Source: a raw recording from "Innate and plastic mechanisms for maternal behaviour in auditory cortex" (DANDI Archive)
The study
Virgin female mice can learn to retrieve isolated pups while co-housed with a mother and litter. The authors imaged calcium in excitatory or inhibitory neurons of female auditory cortex during pure tones, recorded pup distress calls, and calls morphed to be faster or slower, asking how much of the sensitivity to calls is innate and how pup experience and oxytocin shape it.

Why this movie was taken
It is one of many recordings collected to compare responses across animals, cell types and sounds; it was not picked for its content and may be uneventful. Mouse EV35 (C57BL/6) is a pup-experienced, co-housed virgin; left auditory cortex in vivo, two-photon, excitatory neurons. Grey is a calcium indicator (type not recorded); a cell brightens as calcium rises with firing. Pup calls with changed inter-syllable interval were played; the session name includes '61f', listed as a prototypical call, but sound times are not stored. One panel, scale unknown, possibly rotated or mirrored. The clip is 232 frames over 59.14 s (about 0.26 s apart), from raw frames 1638-1871 of 2020, with a 3-frame running mean (0.8 s), light smoothing, fixed contrast and gamma 0.7; no correction for motion or bleaching.

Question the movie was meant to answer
Do excitatory neurons change in calcium while tempo-morphed pup calls are played, and if so which cells and when?

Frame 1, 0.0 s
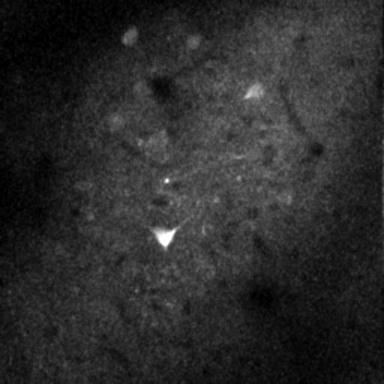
Excitatory neurons of the left auditory cortex are being watched in a living mouse that has lived with a mother and her pups. In such neurons, synaptic drive from thalamus and neighbouring cortical cells triggers spikes, spikes open voltage-gated calcium channels, and the indicator brightens, then fades over a second or so as calcium is pumped out. The experiment asks which cells respond when the gaps between pup-call syllables are shortened or lengthened, a test of how tightly the cortex is tuned to natural call tempo.

At the start, few cell bodies stand out from a dim, diffuse neuropil of labelled axons and dendrites. The brightest is a triangular soma giving off tapering dendrites from its corners, as expected of a pyramidal neuron; a second angular soma and a few rounder ones are fainter. The small bright spot between them is probably a dendrite or axon seen in cross-section. Unlabelled blood vessels leave the dark holes and thin tracks.

One frame cannot separate firing from heavy indicator expression, and the brightest soma is near saturation, so it may be active, strongly labelled, or unhealthy with chronically high calcium. Most neurons are probably near resting calcium, consistent with the sparse firing typical of cortical excitatory cells.

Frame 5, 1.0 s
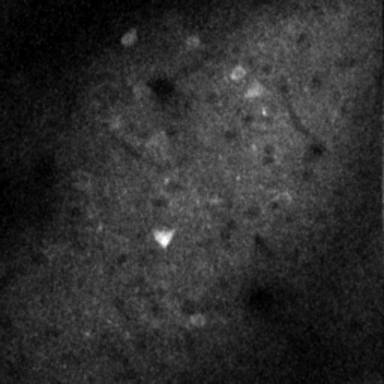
Two neurons probably fire together here, with a wider wave of activity in the processes around them. A ring-shaped soma beside the second angular neuron and another far below the brightest pyramidal cell both start to rise at about 0.5 s, and each has more than doubled by 1.0 s. The diffuse signal of axons and dendrites gains about a tenth at the same moment. The unlabelled vessels and dark holes keep their layout, so calcium entry during spikes explains the pair better than cells drifting into focus.

The rings are what active neurons should look like with indicator in the cytoplasm and little in the nucleus. Simultaneous onset in two distant cells and in the neuropil suggests a shared volley of input, which a sound could provide. Arousal or a spontaneous cortical event could do the same, and sound times are missing.

The brightest pyramidal cell meanwhile begins to dim and its tapering dendrites fade with it, as they would if calcium from earlier firing were being cleared.

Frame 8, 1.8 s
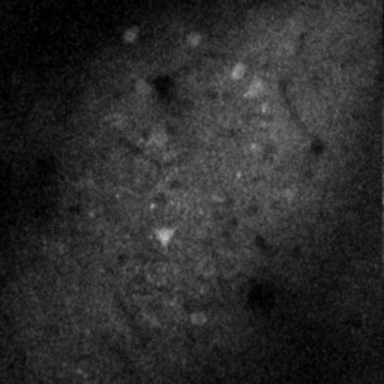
The two co-active neurons reach their peak near 1.3 s and begin to fade, and the neuropil falls back with them. A rise of under a second followed by a slower decline in both cells is what a brief burst of spikes would produce, as calcium enters fast and is pumped out more slowly. The ring beside the second angular neuron looks more filled as it fades, though at this brightness its outline is hard to read.

The cortex also starts to slide sideways after about 1.0 s, by roughly a tenth of a pyramidal soma's width by 1.8 s. Unlabelled vessels and holes move as one piece and keep their arrangement, so this is mainly lateral motion.

The brightest pyramidal soma has lost about half its signal by 1.8 s. Calcium clearance fits that pace, but its fall overlaps the slide, so a small focus change may contribute. A small spot appearing above it from 1.5 s is probably a labelled process, brightened by local calcium entry or by the motion.

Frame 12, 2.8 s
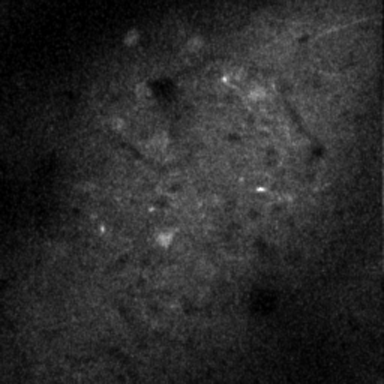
The paired neurons return close to their resting level, completing a calcium transient of about two seconds from onset. Both have dropped below half of their peak by about 2.0 s and neither soma stands out at 2.8 s, while the neuropil has also fallen back. Their matched decline supports a shared burst rather than two independent events.

The cortex finishes its sideways slide: from about 1.8 s it moves back by roughly a sixth of a soma width, and vessels and holes keep the same layout throughout. The motion could have been a small body movement.

Several neurites then light up. Compact spots appear above the brightest pyramidal cell near 2.0 s, farther across the tissue from 2.6 s, and with a short tail where the paired ring neuron had been. A long curving process near the edge of the field is visible by 2.8 s. Stretches of axon or dendrite may be taking up calcium just after the movement, since no soma rises with them, but slight refocusing of very fine processes cannot be excluded.

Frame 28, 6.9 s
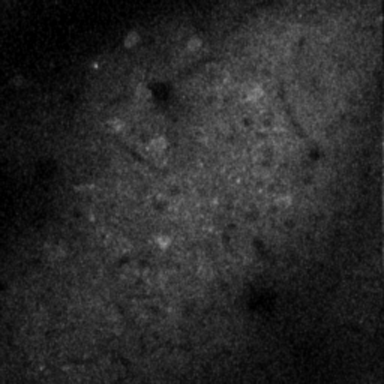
Individual axons or dendrites probably carry calcium signals here while the somata stay quiet. The thin process near the edge of the field shows this best: its outer stretch fades after 2.8 s, a neighbouring stretch lights by 4.1 s, a side branch joins it by 4.9 s, and all are gone by 6.9 s. The neuropil shows a small bump of its own near 5.6 s. The elongated spot peaks near 3.3 s and halves in a little over a second, and another spot far from the pyramidal cells appears at about 3.6 s and persists.

The unlabelled vessels and holes keep the same arrangement and the tissue barely moves, so drift through the focal plane is a weak explanation. Very fine processes are still the structures most sensitive to a small focus change.

The first pyramidal soma continues to dim slowly towards its resting level, which is consistent with calcium clearance. The rounder somata hold almost constant brightness, as expected of cells that are not firing in a stable plane.

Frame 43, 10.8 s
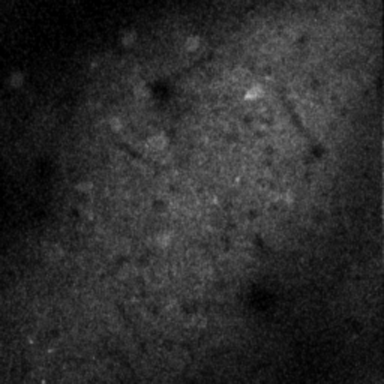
The second angular neuron probably fires: its soma is flat until 7.2 s, climbs by about 70% between 7.4 and 8.2 s, and then declines over the next two to three seconds. A fast rise and slow fall is the signature of spikes admitting calcium that is cleared more slowly. The tissue is almost motionless during the rise and the holes beneath the cell keep their layout, so refocusing is unlikely. The brightest part is one basal corner, perhaps where a dendrite leaves the soma.

Neighbouring somata do not share the rise; the first pyramidal cell gains only slightly near 8.2 s before fading to rest. This activity therefore belongs to one cell rather than to a population volley, and it may be spontaneous.

A faint rounded cell at the far edge of the field brightens from about 9.5 s and is still bright at 10.8 s, a plausible second response. At the end of the interval the neuropil starts to rise again. Without sound times, neither cell can be tied to a call.

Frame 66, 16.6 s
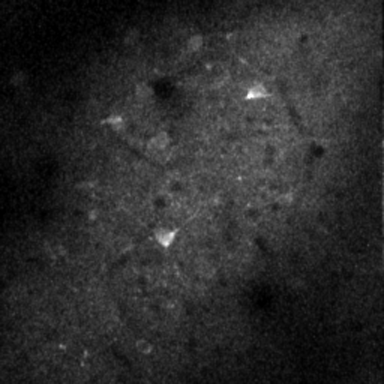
The same two neurons that rose near 1 s brighten together again, more weakly, peaking at about 11.3 s with another neuropil rise of about a tenth. The onset comes 10 s after the first. A second coincidence in a stable plane favours shared synaptic drive; a repeating sound is one candidate, but two events cannot establish a rhythm.

Other cells then fire at their own times. A ring-shaped neuron far below goes from nothing at 13.1 s to more than four times its resting level by 14.1 s, with a dark nucleus throughout, and decays to half over about two seconds. A second, longer neuropil rise accompanies it at 13.5–15 s. An elongated process beside a rounded soma flares from 14.8 s and fades from about 16 s, probably a dendrite or cell edge filling with calcium.

From 16.1 s both angular neurons brighten together and the first regains a thin dendrite. The tissue barely moves then, and the holes keep their layout, so joint firing fits better than a return to an earlier depth.

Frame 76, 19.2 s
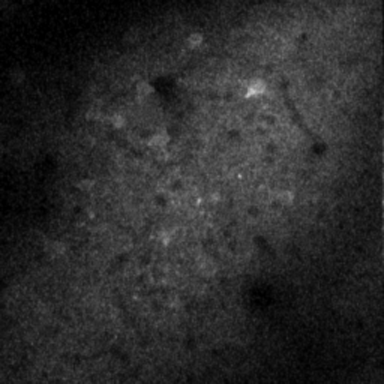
Calcium probably falls in several neurons after their firing, although a sideways slide of the cortex complicates the angular cells. The first pyramidal neuron peaks near 17 s, has lost about half its signal by 18.4 s, and is a faint patch by 19.2 s. The second dims less and keeps its bright basal corner. Between 17 and 19 s the tissue moves sideways by roughly a seventh of a soma width, so part of this rapid loss may come from a small accompanying change in focus.

The distant ring-shaped neuron gives the cleaner decay: it is down to half by about 16.4 s, a trace at 17.4 s and at rest by 18.4–19 s, with its ring shape kept until it disappears. That completes a fast rise and slower fall and strengthens it as a firing cell.

The first cell's slanting dendrite is lost by 17.9 s as a compact spot near its line appears, peaks at 18.4 s and fades within a second. It may be local calcium entry in that dendrite or another neurite. The unlabelled vessels are carried along without changing pattern.

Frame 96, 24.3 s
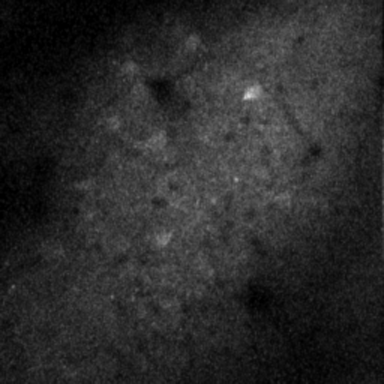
The same two neurons fire together a third time, starting near 21.0 s and peaking at 21.8–22.3 s, again with a neuropil rise of nearly a tenth. The ring beside the second angular neuron roughly doubles and the cell far below triples; both are down to half by about 22.8 s. The three onsets, near 0.5, 10.5 and 21.0 s, are spaced at about ten seconds. Such regularity suggests an external driver, and repeated sound playback is the likeliest one, though its times are not stored.

The second angular neuron also brightens, from 20.5 to 21.5 s, mainly along its basal edge, and dims by 23.6 s. Short neurite streaks flash at 21.0 s and thin processes cross beneath it at 22.5 s, consistent with wider input.

The cortex shifts sideways by up to an eighth of a soma width near 20–21 s and again near 24 s; somata, vessels and holes move together. A rounded cell beyond the large vessel appears at 23.6 s with that second movement, so firing and refocusing are both possible for it.

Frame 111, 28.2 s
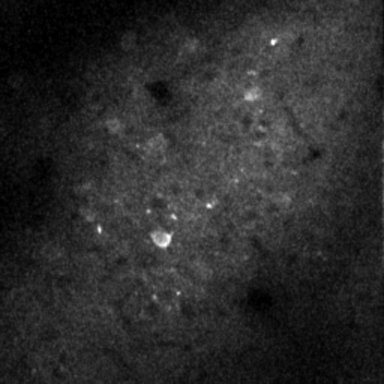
The cortex makes a brief movement at 27 s, and a burst of activity follows it. The tissue steps sideways by about a sixth of a soma width between 26.8 and 27.8 s and settles at a slightly different position, probably with a small change of depth, since the second angular soma and some holes change outline. As it moves, compact spots light up in scattered places between 26.9 and 27.9 s. They could be neurites refocused by the step, or axons and dendrites excited together: in other mouse auditory cortex, brief twitches and the arousal that goes with them alter neuronal activity (PMC13326863).

The first pyramidal cell then gives a strong sign of firing. Its soma is still near rest at 27.6 s and more than doubles by 28.2 s, after most of the step is over. Its darker centre is probably the nucleus, where indicator is sparse.

Earlier, a spot with a short tail beside a rounded soma appears at 24.3–25.3 s, drops to half in about a second and is still faintly visible at 26.9 s, while the soma stays constant. Local calcium entry into a bouton or dendrite is plausible.

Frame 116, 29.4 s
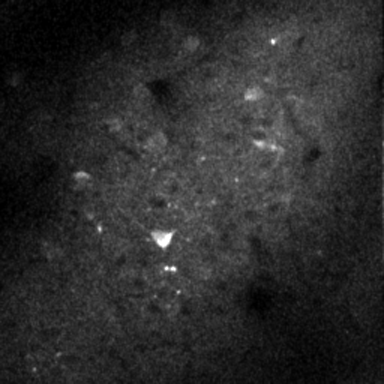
The first pyramidal neuron continues its burst: its soma goes from more than double rest at 28.2 s to over three times rest by 28.7 s, then stays high. Two dendrites brighten with it at 28.4–28.7 s, as calcium entering with spikes would do in soma and proximal branches together. The dark centre fills in at the same time, probably because the bright cytoplasm around and above the nucleus overwhelms it and the display nears its limit. The tissue has largely settled after its earlier step, so sectioning through the nucleus is a weaker explanation. A nucleus dark at lower brightness argues against the overloaded, unhealthy cell I considered at the start: indicator filling the nucleus is a known mark of damage (PMC9699699).

Other elements join in sequence. A cap-shaped soma edge rises from 28.4 s and peaks at 29.4 s, a process below the second angular neuron brightens through 29.4 s, and paired spots beneath the first soma strengthen from 28.7 s. The neuropil is slightly raised throughout. The second angular soma dims a little, so this is not a uniform focus gain. Shared drive after the movement is plausible, but no sound can be assigned.

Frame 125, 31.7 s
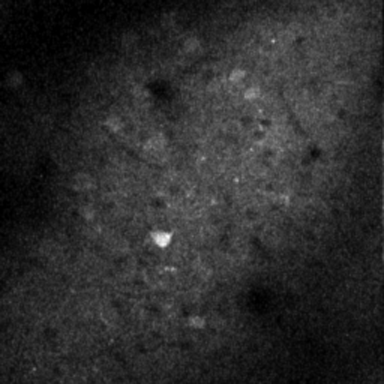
The same two neurons fire together a fourth time. One lies beside the second angular neuron and the other far below the first pyramidal cell; both begin to rise at about 31.2 s and show filled somata by 31.7 s, with the neuropil up by several percent. The tissue is nearly still during the rise and vessels and holes keep their layout, so refocusing is unlikely. The onset again follows the previous one by about ten seconds (0.5, 10.5, 21.0 and 31.2 s), which strengthens the case for a regularly repeated stimulus such as the pup calls, although no sound record confirms it.

Before this, the earlier burst winds down. The process below the second angular neuron fades by 30.7 s, the paired spots fall to half within about a second and a half of their 29.7 s peak, and the cap-shaped soma dims into a faint ring, all consistent with calcium clearance. A further compact spot between the angular cells peaks at 30.0 s and decays. The first pyramidal soma remains bright, perhaps because it keeps firing.

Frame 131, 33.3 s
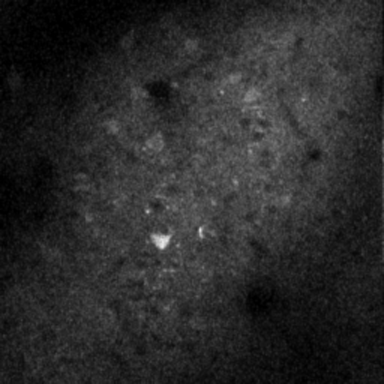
The two neurons that fired together now decline together, as expected when calcium is cleared after a shared burst. Both peak near 32.0 s, fall to half at about 33.0 s, and are faint by 33.3 s; the neuropil returns to rest at the same time. A half-decay of about a second after a rise of under a second matches their three earlier transients, and the unlabelled vessels and holes stay in place.

The second angular soma remains at its resting level through this event, and the first pyramidal soma changes little, so the shared drive reaches only a few of the visible cells.

Local signals continue among the processes. A spot above the first pyramidal cell strengthens from 32.8 s, and a short curved process flares beside that cell at 33.0–33.3 s; neither has a soma rising with it. They are probably dendrites or axons taking up calcium, though refocusing of such fine structures cannot be excluded. Regular timing makes a call response to the pair's input plausible, but sound times would be needed to show it.

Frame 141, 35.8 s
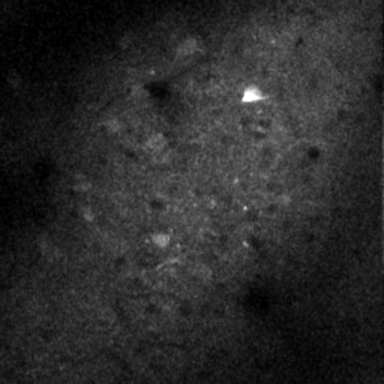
The second angular neuron probably fires during this interval, its strongest activity so far. Its soma rests until 33.3 s, rises by more than half by 33.8 s, holds until about 34.3 s, then climbs until its basal edge reaches the display limit at 35.8 s. Two bursts, the second adding calcium before the first has cleared, would fit. The holes beneath it stay put and the tissue hardly moves, so a focus change does not explain the rise. A thin process at the cell's other corner brightens with it, probably one of its dendrites.

The first pyramidal soma does the opposite, losing about half its signal between 33 and 35.8 s. Its outline pales as it dims, which is consistent with calcium clearance after its long burst. The two cells therefore receive different drive.

A slender neurite below the first cell appears by 33.8 s and persists, while the curved process beside it peaks near 33.8 s and falls to half within about a second, so brief local calcium entry is likely there. The timing of the angular cell does not match that of the synchronous pair, and no call can be assigned.

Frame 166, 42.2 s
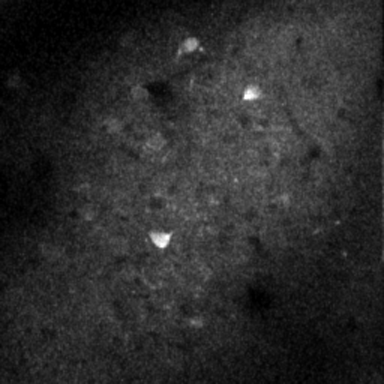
A rounded neuron beyond the large vessel fires, giving one of the clearest single-cell calcium transients so far. Its soma begins to rise at about 36.1 s, reaches nearly five times rest at 37.6 s, and is still more than double at 42.2 s. A curved dendrite reaching toward the vessel lights with the soma and fades first, by about 40 s. Its fall, halving roughly every three seconds, is slow enough that continued firing may prolong it.

The first pyramidal cell follows, from near rest at 37.4 s to a bright triangle with two dendrites by 37.9 s, then declines to 41.5 s and begins to climb again at 42.2 s. The tissue moves little, so the staggered onsets point to separately driven cells. The second angular neuron dims slowly.

The synchronous pair fires a fifth time, rising from about 41.1 s and peaking near 42 s with a neuropil rise of several percent. The cell far below triples, while the one beside the second angular neuron gains only about a third. The ten-second spacing holds while the upper cell's response varies, as might happen if the repeated stimulus changed from trial to trial.

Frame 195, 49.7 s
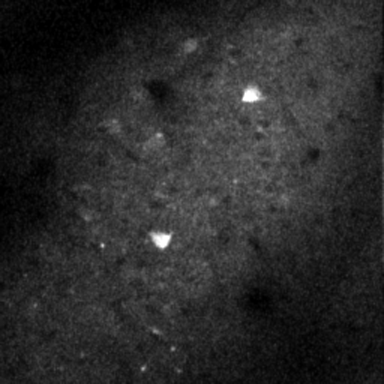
The two angular neurons fire at different times. The first climbs from 42.2 to a peak near 43 s, dims to about 60% of that by 47 s, and brightens again to 48.4–48.9 s. The second dims steadily until 46.1 s, then jumps by more than half by 46.6 s and stays bright near the display limit. The tissue moves by only a small fraction of a soma during either rise, and the holes beneath the second cell keep their layout. Calcium entry and clearance, with separate drive to each neighbour, therefore explain the mismatch.

A compact spot between them lights at 42.5 s, peaks near 43.3 s, nearly fades and returns at 45.8 s, while a second, at the edge of a rounded soma, rises from 46.1 s, peaks at 47.4 s and halves in about two seconds. Both look like repeated or isolated calcium entry in a bouton, spine or thin dendrite.

The rounded neuron beyond the large vessel keeps declining smoothly in a still tissue, approaching rest by 49.2 s. A decay this long suggests tapering activity after its main burst. None of these cells follows the pair's ten-second spacing, so they may be firing spontaneously.

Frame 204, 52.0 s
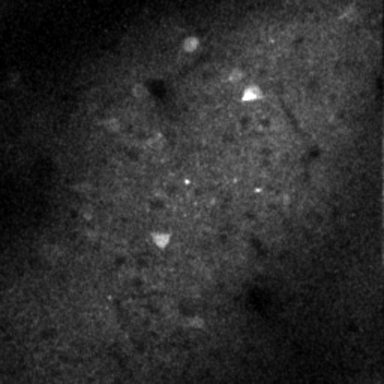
The rounded neuron beyond the large vessel fires a second time: having almost returned to rest at 49.2 s, it climbs by about four fifths by 50.7 s and then begins to decline. The tissue is nearly still, so renewed spiking explains its crisper outline better than refocusing. Meanwhile the first pyramidal neuron clears calcium, its soma dimming smoothly from 49.7 to 52.0 s with its triangular outline kept. The second angular cell dims slightly from its maximum, and its upper part pales before the basal edge.

Compact spots between the angular cells light in turn: one peaks near 50.4 s and fades within about a second, while two others appear by 50.4–50.7 s and persist. They are probably neurites taking up calcium locally, since no soma rises with all three.

At about 51.7 s the synchronous pair begins to rise for the sixth time, one soma beside the second angular cell and one far below the first, together with the neuropil. The onset again falls about ten seconds after the last. Six evenly spaced co-activations in an unchanged plane are hard to explain except by repeated common input.

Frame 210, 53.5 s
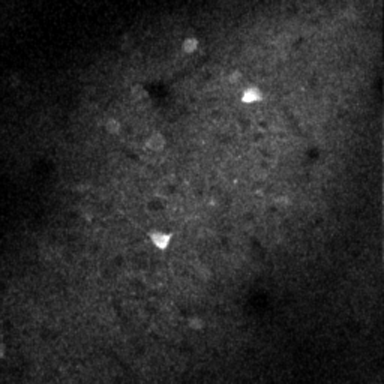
The synchronous pair completes its sixth transient, the strongest yet for the cell far below, which rises to about four times rest. Both peak at 52.2–52.5 s and fall to half by about 53.0–53.3 s, and the neuropil gains more than a tenth and falls back with them. The same rise of under a second and decay of about a second has now recurred six times at intervals of about ten seconds, with vessels and holes unchanged. Shared firing, not cells crossing focus, is the best reading, and a repeated sound is the likeliest cause of the regularity.

The two brightest neurite spots fade over about a second at the same time, and two rounded somata below the large vessel change little.

The first pyramidal cell dims to about 53.0 s and then brightens sharply by 53.5 s, with fine dendrites appearing at its corners in the same step. Calcium entering soma and dendrites together fits. This rise starts more than a second after the pair's and has not consistently followed it before, so it is more likely independent activity than a delayed part of the same response.

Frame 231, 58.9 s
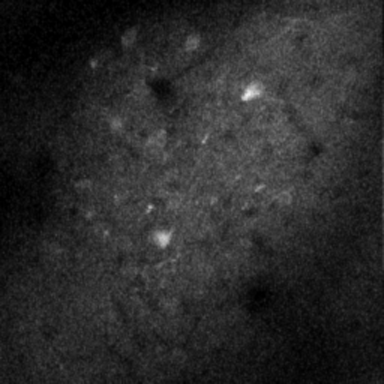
The first pyramidal neuron fires and then clears calcium. Its soma reaches the display limit by 54.3–55.6 s and dims gradually to 57.9 s with its outline kept; its two slanting dendrites brighten with the rise and fade before the soma does. The second angular cell also gains somewhat by 55.3 s, then declines.

A rounded soma near the large vessel, steady for tens of seconds, rises by about 60% between 54.8 and 55.8 s and falls to half within about a second, so it probably fires too. Just before it, a spot on the rim of the neighbouring soma appears by 54.0–54.3 s, peaks near 54.8 s and halves in about two seconds. It sits where a spot flared near 47 s, suggesting the same bouton or dendrite taking up calcium again. A spot beside the pyramidal cell peaks at 55.3 s.

From 58.2 s the cortex slides sideways by about a quarter of a soma width by the end of this interval. Both angular somata blur and lose signal, holes smear, and a rounded soma beyond the vessel that faded early in the recording becomes visible again. This is movement, probably with a small depth change.

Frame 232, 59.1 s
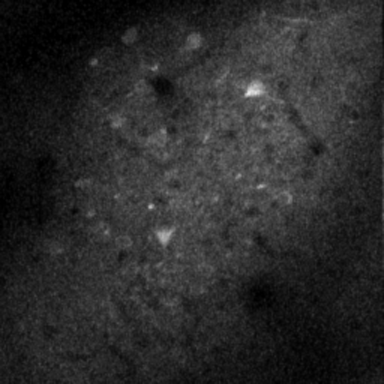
The cortex is still displaced by its recent movement, and no excitatory neuron shows a calcium rise in this last quarter second. The first pyramidal soma looks more sharply triangular but is dimmer than before, and the second angular soma holds about the same brightness. Somata, neurites, vessels and holes shift together, so the loss of signal in the first cell need not mean faster calcium clearance. A doubled spot near the first cell becomes single, as expected if the running mean had blended two tissue positions.

The plane probably also differs slightly in depth: both angular somata regain the narrower shapes they had in the first half minute, and the rounded soma beyond the vessel remains visible. A thin neurite below the first cell nearly vanishes and a faint ring-shaped neuron appears beside it, which refocusing could explain.

The movie ends with firing likely in several separate neurons and with two neurons that rose together six times at about ten-second intervals. That regularity fits repeated calls, but no stored sound time ties it to them, and preference for call tempo remains untested.

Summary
Excitatory cortical neurons convert synaptic drive into spikes; spikes admit calcium, which brightens the indicator until it is cleared. The main event here repeats. Two distant neurons, one beside the second angular cell and one far below the first pyramidal cell, brighten together six times, with onsets near 0.5, 10.5, 21.0, 31.2, 41.1 and 51.7 s. Each transient rises in under a second and halves about a second after its peak, while the surrounding axons and dendrites brighten by roughly 5–15%. Unlabelled vessels and holes keep their layout, so shared firing fits better than cells crossing focus.

Other cells fire on their own schedules: the second angular cell (7.4–8.2, 33.3–35.8 and 46.1–46.6 s), a distant ring-shaped neuron (13.1–18 s), the rounded cell beyond the large vessel (36.1–37.6 s, again at 50–51 s) and the first pyramidal cell (27.6, 37.4, 42.2, 47.4 and 53 s). Movement is mostly sideways, by up to a quarter of a soma width. A small change of plane near 27 s partly reverses after 58.2 s. Most other rounded somata stay almost constant.

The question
Yes for calcium change, probably for a sound response, and not testable for call tempo. The pair's co-activation recurs about every 10.2 s, no other visible soma does so at all six events, and a regular external driver is the likeliest cause. In a second tempo-morph recording from this mouse, the same lower cell again rises about every ten seconds, and its partner does so strongly only at some events; a one-minute clip of its recording with prototypical and non-prototypical calls shows no such rhythm in them. Few responsive cells is what other work predicts: in awake rat auditory cortex a sound drives high firing in under 5% of neurons at any instant (PMC2214813). But sound times are missing, and a movement or arousal response to each sound could contribute. The angular and rounded cells do not follow the rhythm, so they may be spontaneous. Aligning traces to the logged call onsets and tempos would settle this.

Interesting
A variable partner. The upper cell of the pair rises by about 170% at the first event but only about a third at the fifth, while the lower cell always at least doubles. The upper cell may prefer some tempos, or may simply be less reliable. Confidence is high for the difference, low for its cause. Sorting events by played tempo would test it.

Local signals without somatic ones. Compact spots beside one rounded soma and its neighbours appear near 25, 47 and 55 s and halve in one to two seconds while the rounded soma changes little; the last two share a site. They could be boutons or dendrites receiving calcium locally. Confidence is moderate to low, since fine neurites are sensitive to focus. Fast volumetric imaging with a structural marker would help.

Activity after a movement. A sideways step near 27 s coincides with scattered neurites lighting up, and the first pyramidal cell fires within a second. Movement and arousal can change auditory cortex activity, but the step also altered focus. Confidence is low. Video of the animal and pupil tracking would separate the two.

